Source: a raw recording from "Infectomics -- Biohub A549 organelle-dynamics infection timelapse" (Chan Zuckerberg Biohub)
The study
The archive films live A549 human lung adenocarcinoma cells carrying fluorescent reporters in 3D over time, uninfected or infected with Zika or dengue virus. With this marker there are 6 uninfected fields and 30 fields labelled dengue, MOI 5.

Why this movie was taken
It is one field of the uninfected control (no virus or vehicle added, per the archive); nobody chose it for what it shows. Row C wells may have had a treatment the archive does not record. Left: light-sheet fluorescence, green = SEC61B (endoplasmic reticulum), magenta = pAL40 (viral infection reporter). From general knowledge, such sensors are anchored in the endoplasmic reticulum and move into the nucleus when cut by the viral protease. Right: label-free phase, one plane, same field. 67 frames, 30 min apart, 3 to 36 h after the other wells were infected (if the archive's time is that of the first frame); 0.227 µm per pixel. Fluorescence is a projection that may miss part of the cells' depth, reduced in size, gamma 0.7, fixed contrast; bright parts can saturate. Bleaching, drift and focus are uncorrected.

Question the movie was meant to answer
Without added virus, how do the cells, their endoplasmic reticulum and the reporter signal look and behave over this time?

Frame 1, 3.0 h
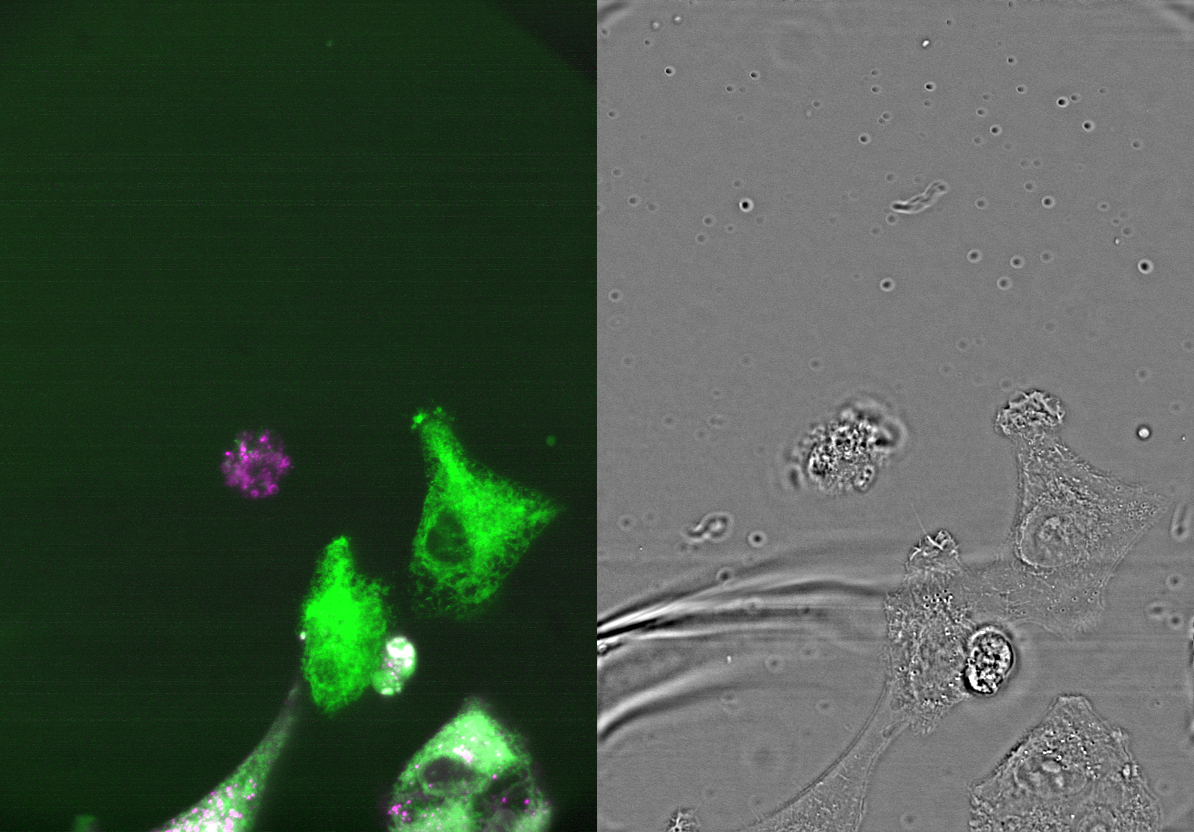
These A549 cells, from a lung adenocarcinoma, carry a tag on SEC61B, a subunit of the channel that threads new proteins into the endoplasmic reticulum (ER). The ER is one continuous membrane, running from the nuclear envelope through dense central stacks to fine peripheral tubules. Dengue and Zika viruses build their replication sites on it. The pAL40 sensor probably sits in that same membrane until a viral protease frees it to enter the nucleus. No virus was added here, so this field probes how the ER and the intact sensor behave on their own.

The culture is sparse, with a few spread cells. In the upper one, SEC61B resolves a lacy tubular network around a dark nucleus and extends into a narrow arm; its neighbour's ER is denser, perhaps because that cell is thicker. Neither shows obvious pAL40, whereas the two cells at the lower edge carry both markers, so sensor expression is uneven. In the lower cell whose nucleus is visible, pAL40 lies in the cytoplasm with bright puncta, possibly lysosomes or aggregates, and the nucleus stays dark, as expected of uncut sensor. A compact, very bright round body and a ragged pAL40-speckled one with little SEC61B are probably dying or dead cells, so some death precedes filming.

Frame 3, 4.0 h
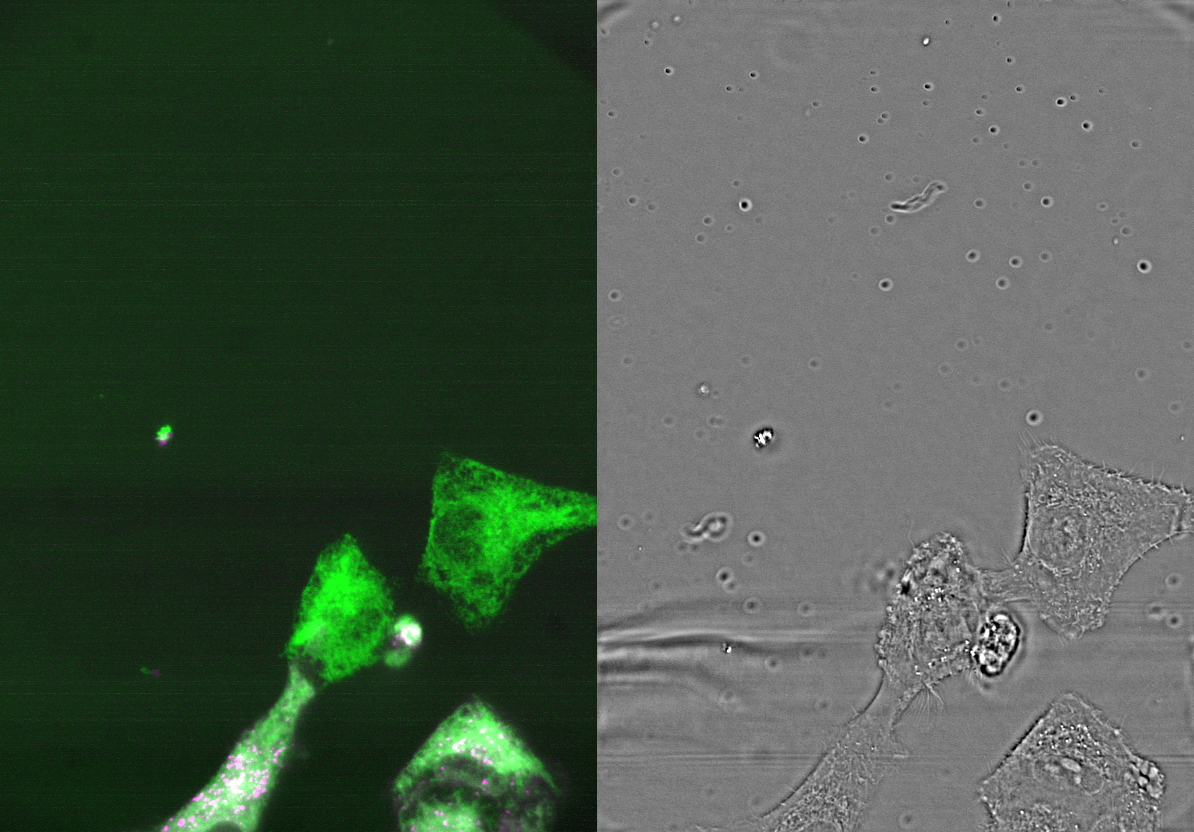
The upper cell is changing its direction of spread, and its ER is remodelling with it. Its upper arm, which ended in a ruffled tip, was pulled in by 3.5 h, leaving fine spikes that are probably retraction fibres, while a new arm grew to the side and filled with SEC61B. Such fast switches probably reflect adhesions releasing at one end while actin pushes out another. The ER follows, probably because its tubules are pulled along microtubules. The network also looks more open by 4.0 h, consistent with a flatter cell.

The pAL40-positive cell at the lower left widens the process that meets the denser cell, and ER and pAL40 puncta move further into it. In the neighbouring pAL40-positive cell, the nucleus remains dark, so there is no sign of sensor cleavage.

The ragged pAL40 body was gone by 3.5 h, which fits loosely attached, dead material. A small bright fragment now lies nearby, but its origin is unclear.

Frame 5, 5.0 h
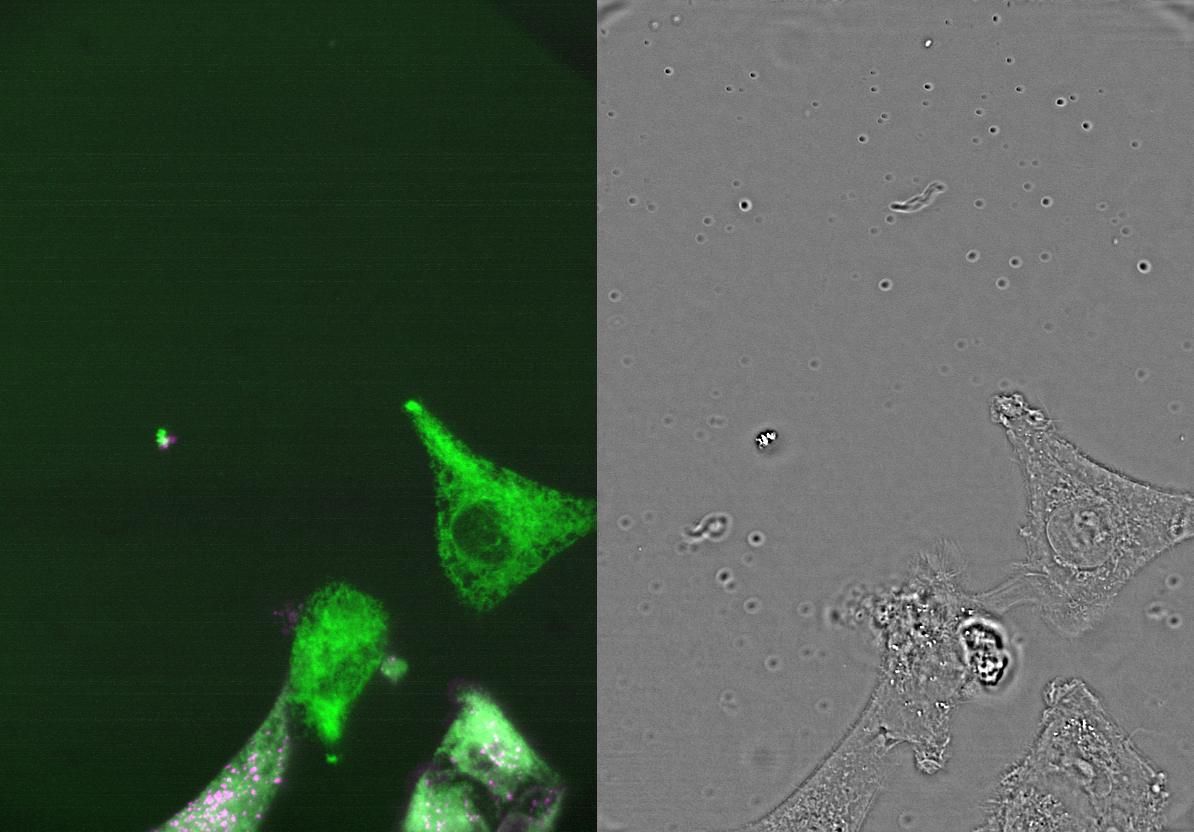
The two SEC61B-only cells are both still choosing a direction, and ER enters their new protrusions within 30 to 60 minutes. The upper cell has rebuilt an arm on the side it withdrew from earlier while keeping its side arm. ER runs along it as a dense strand to a bright tip just behind a ruffle, probably guided by microtubules, and the nuclear envelope now stands out as a ring. Its denser neighbour reverses: the upper edge withdraws, leaving probable retraction fibres, while an ER-filled process with a ruffled end pushes out below.

In the lower right pair, a new ruffled corner carries faint pAL40 but little SEC61B. Some pAL40 may therefore lie outside the ER, so my assumption of a purely ER-bound sensor may be too simple. The visible nucleus shows no clear pAL40 gain.

The bright round body dims in fluorescence but persists in phase, so it probably left the projected depth.

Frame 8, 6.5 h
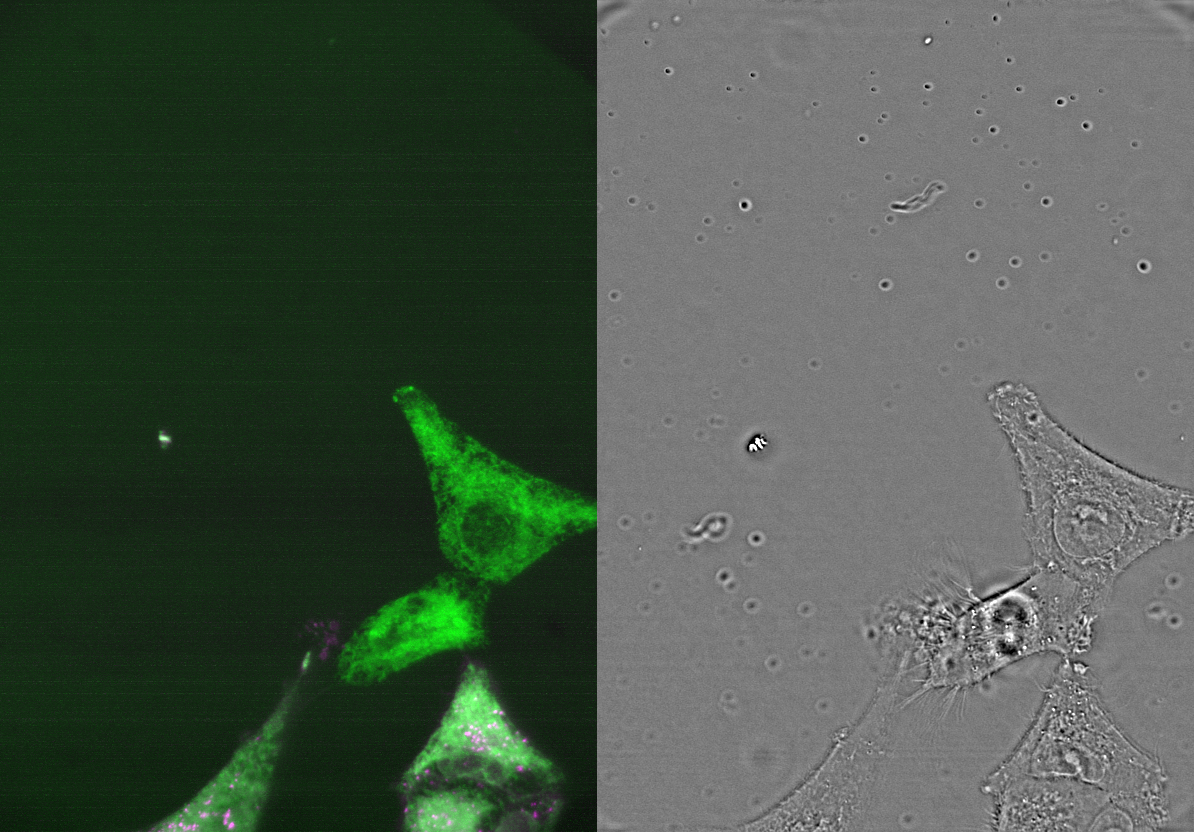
The denser SEC61B-only cell has turned and is moving toward its neighbours, giving up its lower process and its link with the pAL40-positive cell at the lower left. Its nucleus appears briefly as a dark oval at 5.5 h. By 6.0 h the lower process is gone and the ER is gathered into parallel bands, and by 6.5 h the body is elongated obliquely. Many retraction fibres trail behind it while a thin front reaches the upper cell and the tip of the lower right pair. The bands probably reflect ER squeezed or folded as actomyosin contracts a thick cell. ER enters the thin front only sparsely so far.

The lower left cell's process, freed of its partner, thins to a strand with a small bright tip that may still be anchored. The upper cell withdraws its facing edge slightly, while its arm widens and ER fills it as a network.

The dying round body can no longer be separated from the dense cell in phase; overlap or engulfment are both possible. pAL40 still shows no clear nuclear gain.

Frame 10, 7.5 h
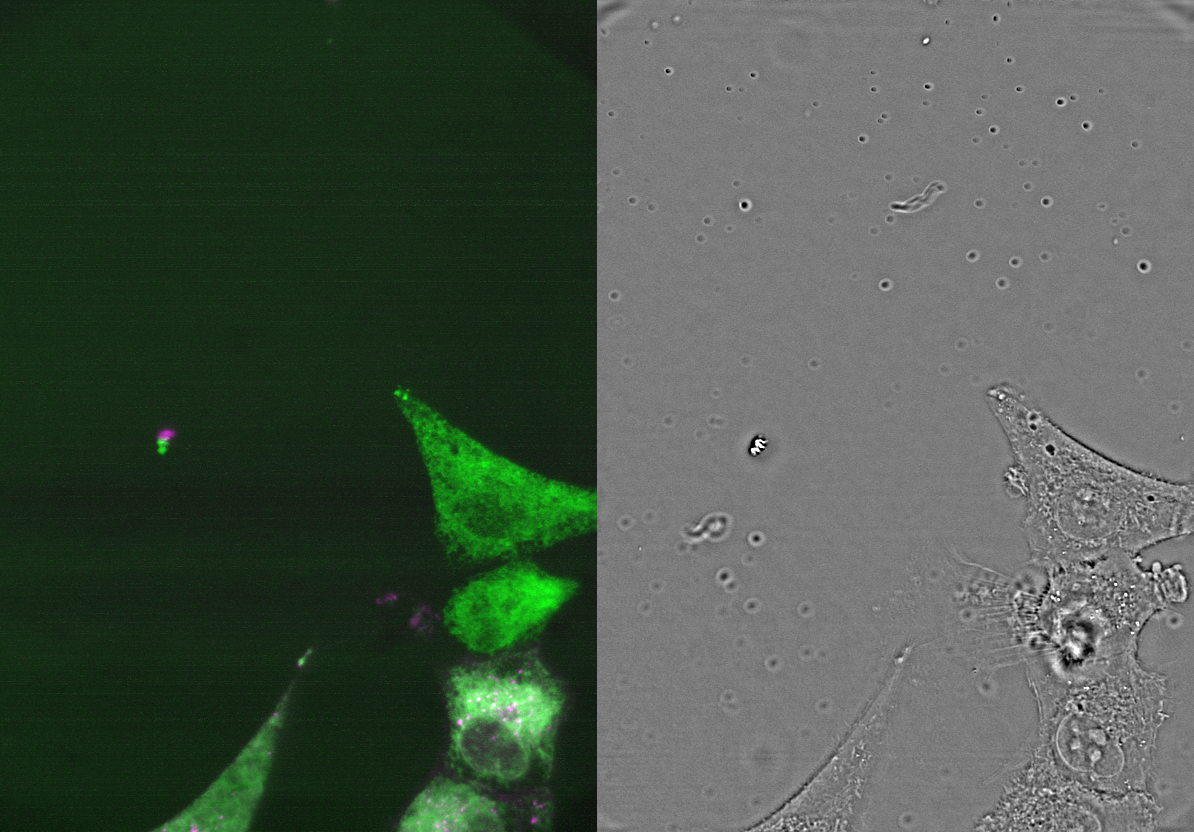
The denser SEC61B-only cell is pulling its body through the gap between its neighbours. Its rear detaches, leaving long retraction fibres, while its ER changes from parallel bands to a compact wedge toward a new ruffled front. This supports contraction as the source of the bands, though cell thickness may hide the network. The refractile round structure travels with the cell, so it is probably inside or on it, but it could simply be the thick cell body.

pAL40-positive, SEC61B-poor fragments become more visible at its trailing edge by 7.0 h, then lie behind it as separate clumps. They may be debris from the dead cell or membrane left by the withdrawn process.

The upper pAL40-positive cell of the lower right pair broadens its pointed end into a front against the dense cell, and fine ER enters it. Its nucleus stays dark, so the sensor still looks uncut. The upper cell's arm tapers as its ruffle shrinks. The lower left cell's tip barely moves while its strand thins, which supports anchoring.

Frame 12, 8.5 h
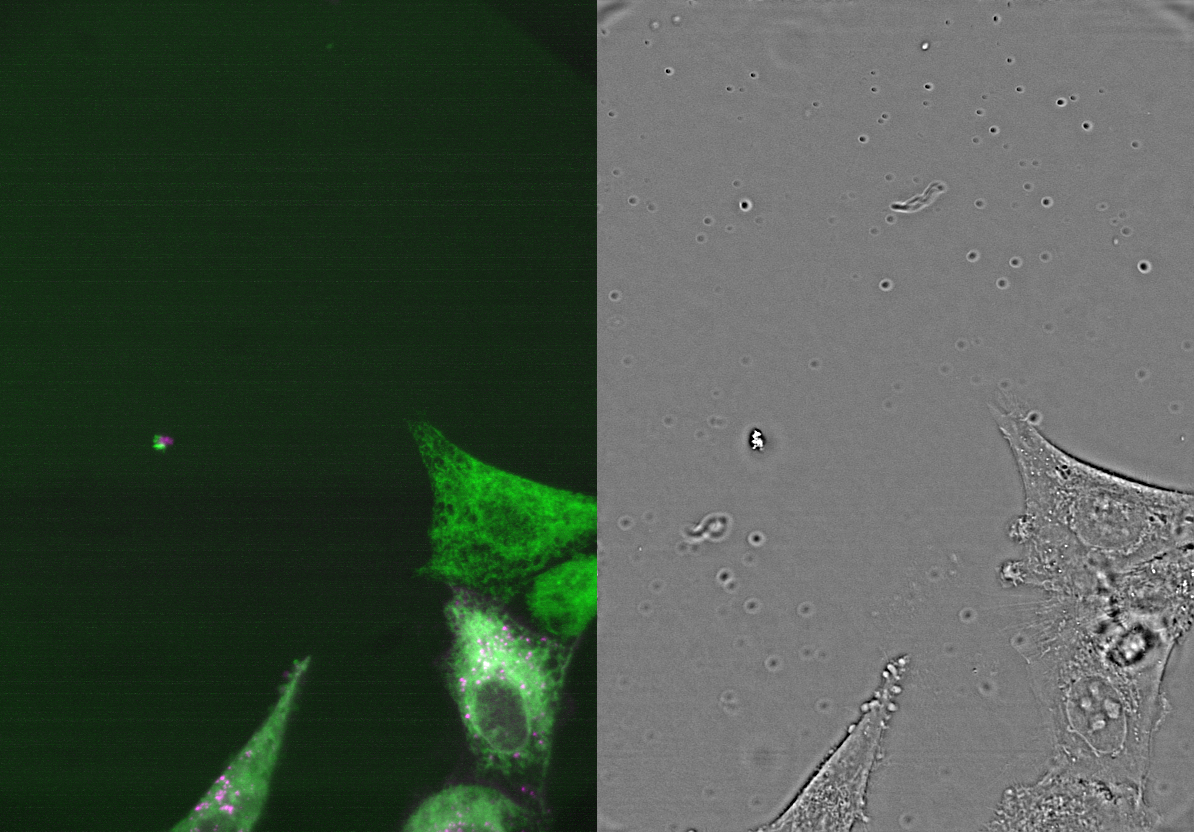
The lower left cell has probably divided. By 8.0 h it had drawn in its whole process and only a smooth, refractile dome remained, trailing parallel retraction fibres. In the adjoining field of this well, what is probably its other end rounds up at the same moment, so the whole cell rounded rather than one anchor giving way. By 8.5 h an arm again reaches nearly the same point, now thicker, refilled with ER and pAL40 puncta and beaded with blebs. Daughters are known to respread along their mother's retraction fibres (PMC7614879), and the blebs fit a cortex still contractile after division.

The denser cell clears the gap and its rear tail comes in. The pAL40 clumps lay over that tail and shifted with it before vanishing, so they were probably in or stuck to it rather than left behind, as I wrote.

Both neighbours spread into the vacated space. The upper cell puts out a ruffled corner and its ER opens into a lacy network, while the pAL40-positive cell lengthens up to meet it. That cell's pAL40 puncta disperse and its nucleus becomes a narrower oval, probably stretched with the cell. The nucleus remains dark, so the sensor still looks uncut despite this reshaping.

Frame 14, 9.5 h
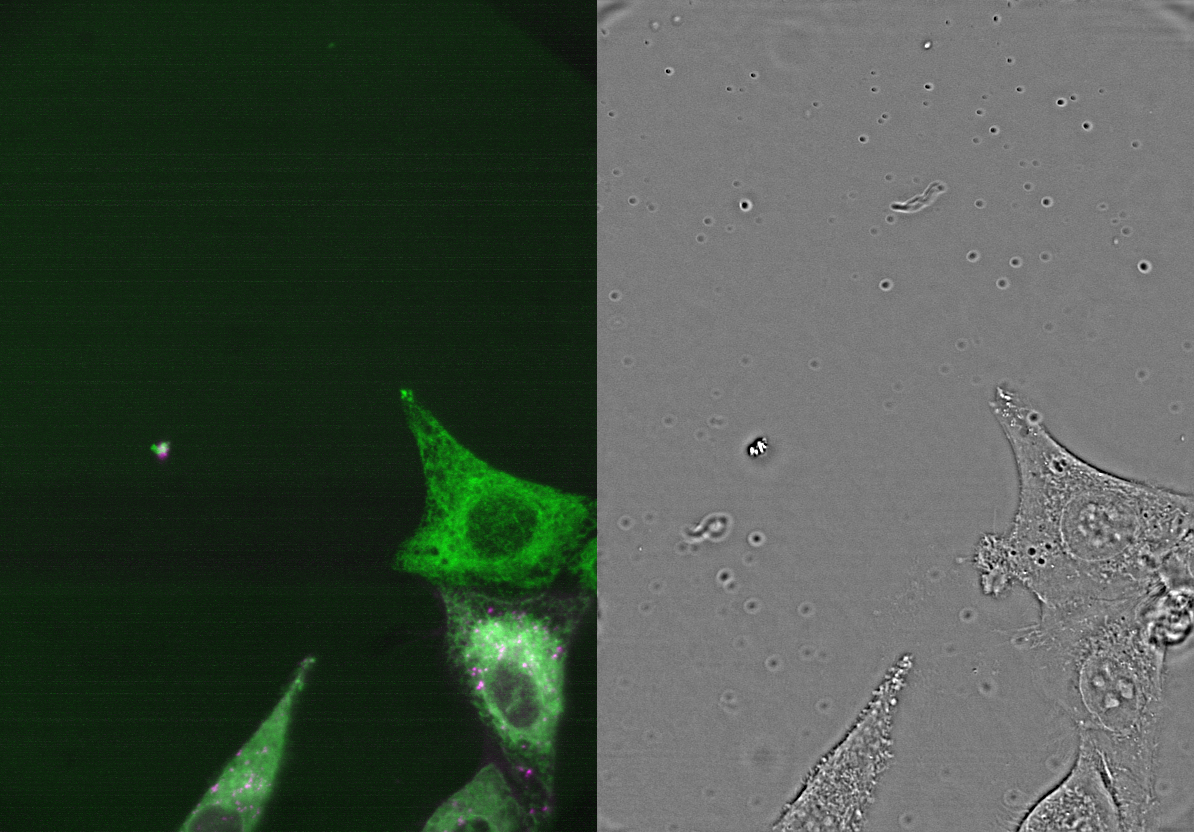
The upper cell takes over the space its denser neighbour leaves and probably drinks in medium as it spreads. Its ruffled corner grows, and by 9.0 h round vesicles, which show as holes in the SEC61B network, have gathered just behind it. They are probably macropinosomes, formed when ruffles fold back on themselves, though lipid droplets would also exclude ER. ER reaches the end of its lengthening arm as a bright tip, and its nucleus now stands out clearly.

The pAL40-positive cell below follows: its nucleus shifts toward the upper cell and ER thins to a lacy fringe at their border. SEC61B strands across that nucleus are probably folds of the nuclear envelope. The nucleus shows no pAL40 gain. By 9.5 h its lower partner's broad ruffled edge has become a smooth, pointed process.

The refractile structure moves out with the dense cell, supporting a link between them. The lower left cell shows a dark nucleus at the edge of view from 9.0 h, while a second nucleus lies in the adjoining field, in what was probably the other half of the same mother. Two nuclei where one had been support the division I inferred. This daughter keeps its tip while its blebs shrink, consistent with a cortex relaxing after mitosis.

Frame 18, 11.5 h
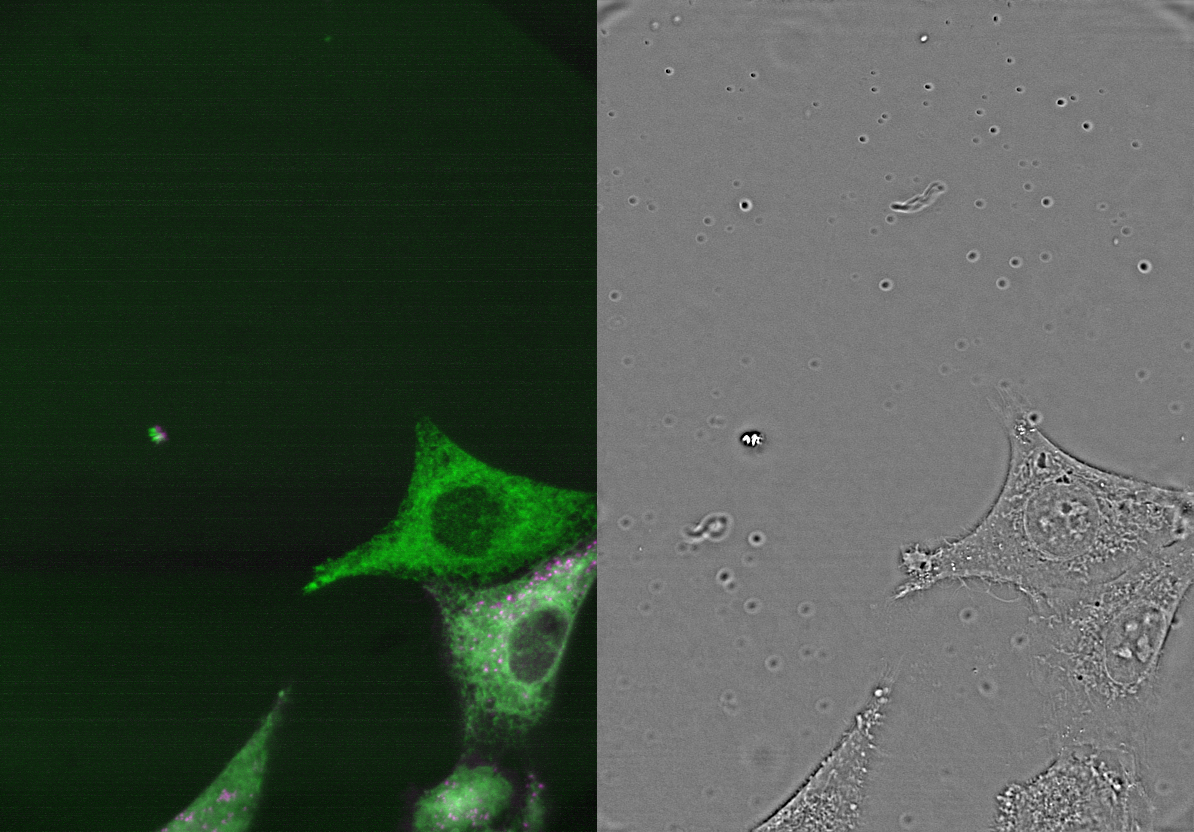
The upper cell commits to a new direction once its dense neighbour has left the field, by 10.5 h. Its ruffled corner grows into a long arm that ER fills to a bright, forked tip, while its older arm loses its bright ER tip by 10.0 h and shortens. The nucleus shifts toward the new arm, probably pulled by the cytoskeleton.

The pAL40-positive cell below stretches along that cell into the vacated gap, its nucleus following. Its pAL40 puncta shift toward the shared border, which would fit vesicles moving along microtubules but could simply be carriage with the cytoplasm. The nucleus stays dark, so cleavage still has no support.

Its lower partner abruptly pulls in its pointed process, showing a thick, lobed edge at 10.0 h, then flattens into a granular margin by 10.5 h. This suggests a burst of contraction and blebbing, then re-adhesion. No split is visible, but part of the cell lies out of view and the brief rounding resembles the lower left cell's, so an unseen division is possible. The lower left daughter's tip recedes by about 7 µm between 9.5 and 11.5 h, so its reach along the old fibres is not held.

